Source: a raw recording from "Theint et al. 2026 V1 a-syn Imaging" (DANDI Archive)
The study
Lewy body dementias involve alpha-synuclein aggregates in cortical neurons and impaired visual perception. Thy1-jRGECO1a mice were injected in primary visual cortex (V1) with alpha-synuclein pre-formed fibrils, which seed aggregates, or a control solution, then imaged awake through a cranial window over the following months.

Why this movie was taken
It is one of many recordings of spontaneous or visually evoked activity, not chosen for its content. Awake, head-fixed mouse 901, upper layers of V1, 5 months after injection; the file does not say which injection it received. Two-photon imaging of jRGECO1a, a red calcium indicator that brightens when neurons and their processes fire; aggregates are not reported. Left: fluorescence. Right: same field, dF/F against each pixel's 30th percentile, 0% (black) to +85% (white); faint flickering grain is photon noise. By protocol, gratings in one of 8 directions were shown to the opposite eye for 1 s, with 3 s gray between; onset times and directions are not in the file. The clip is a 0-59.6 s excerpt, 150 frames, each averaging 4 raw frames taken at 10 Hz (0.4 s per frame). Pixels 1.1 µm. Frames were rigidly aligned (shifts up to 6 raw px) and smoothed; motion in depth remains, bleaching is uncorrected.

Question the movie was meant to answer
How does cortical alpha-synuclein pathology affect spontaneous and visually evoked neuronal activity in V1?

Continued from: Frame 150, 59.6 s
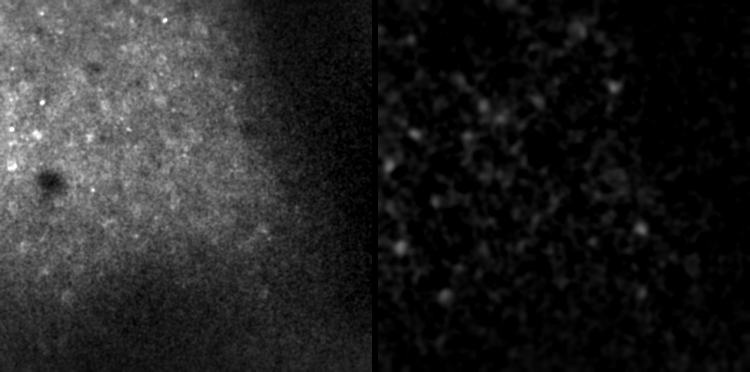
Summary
Pyramidal neurons in upper V1 receive visual, local and long-range input. When they spike, calcium enters and jRGECO1a brightens, then fades as calcium is cleared; in Thy1-jRGECO1a mice the signal halves in under 0.2 s [PMC6181368]. Over this minute, a small, changing minority of neurons was strongly active at any moment. About half a dozen cells were active at 0.0 s, and four stood out against falling neuropil at 21.2 s. Some somata faded within a second, consistent with single bursts, while others stayed bright for seconds (48.4-53.2 s), probably through repeated spiking.

Dendrites and axons brightened together on a steady 4.0 s beat, near 0.8, 4.8, 8.8, 12.8 s and onward to 52.8 s. Neuropil was higher just after the beat than later in the cycle in 14 of 15 cycles. Extra volleys came between beats, for example at 3.2, 24.0, 39.2 and 47.2 s. The deepest lulls came at 26.0-28.0 and 58.4-58.8 s, when neuropil fell about 10% below baseline. The tissue probably shifted slightly in depth near 21, 39, 44, 47 and 54 s, which swapped part of the visible set of cells, but the abrupt drops at 3.6, 26.8 and 58.8 s show no sign of movement.

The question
This movie does not answer whether alpha-synuclein pathology alters V1 activity. The animal's injection is unknown, aggregates are not reported, and one recording has no control. Elsewhere, striatal fibril seeding raised spontaneous activity and synchrony in somatosensory cortex nine months later [PMC8643497], but nothing here shows whether that applies. What the clip does support is that this cortex still responds to the gratings five months after injection. The beat matches the 4 s stimulus cycle, and it is absent from two black-screen recordings of the same mouse at 3 months. The increase scales with tissue brightness, so uniform screen light cannot explain most of it; in two other mice the 4 s signal did look like added light, so a small share here is possible. Neuropil responses to gratings are also more reliable than somatic ones in other V1 work [PMC5519560]. Somatic activity was modestly higher after the beat, in 12 of 15 cycles, but no single cell followed most gratings, as changing directions would predict. An answer needs stimulus times, depth-corrected event rates and many fibril- and control-injected mice.

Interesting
1. Two neurons about 90 µm apart, one mid-field and one near the dim margin, repeatedly fire together: from 0.4 to 1.6 s, and at 39.2, 47.2, 49.2 and 53.6 s. Their traces correlate at about 0.8, far above other pairs. Several of these events fall between beats, so shared spontaneous input is likelier than shared direction preference alone. I am confident of the pairing, less so of its cause, since the plane shifts hide both cells together. Aligning their events to grating direction and running speed, with volumetric imaging, would test this.

2. Neuropil and somatic activity partly separate: neuropil rises with few strong somata at 8.8 s, whereas strong somata stand in subsiding neuropil at 21.2 s. Incoming axonal or subthreshold dendritic drive may not always recruit local firing. Confidence is moderate, because cells outside the plane also feed the neuropil. Axon-targeted indicators with a static second fluorophore could test it.

3. Several small puncta persist from 0.0 to 59.6 s without matching dF/F events. They are probably jRGECO1a in lysosomes, which is known in these mice and responds poorly to calcium [PMC4846379, PMC6181368], though lipofuscin is possible. They need not mean disease. Histology for LAMP1 and phosphorylated alpha-synuclein, compared across treatments, could identify them.

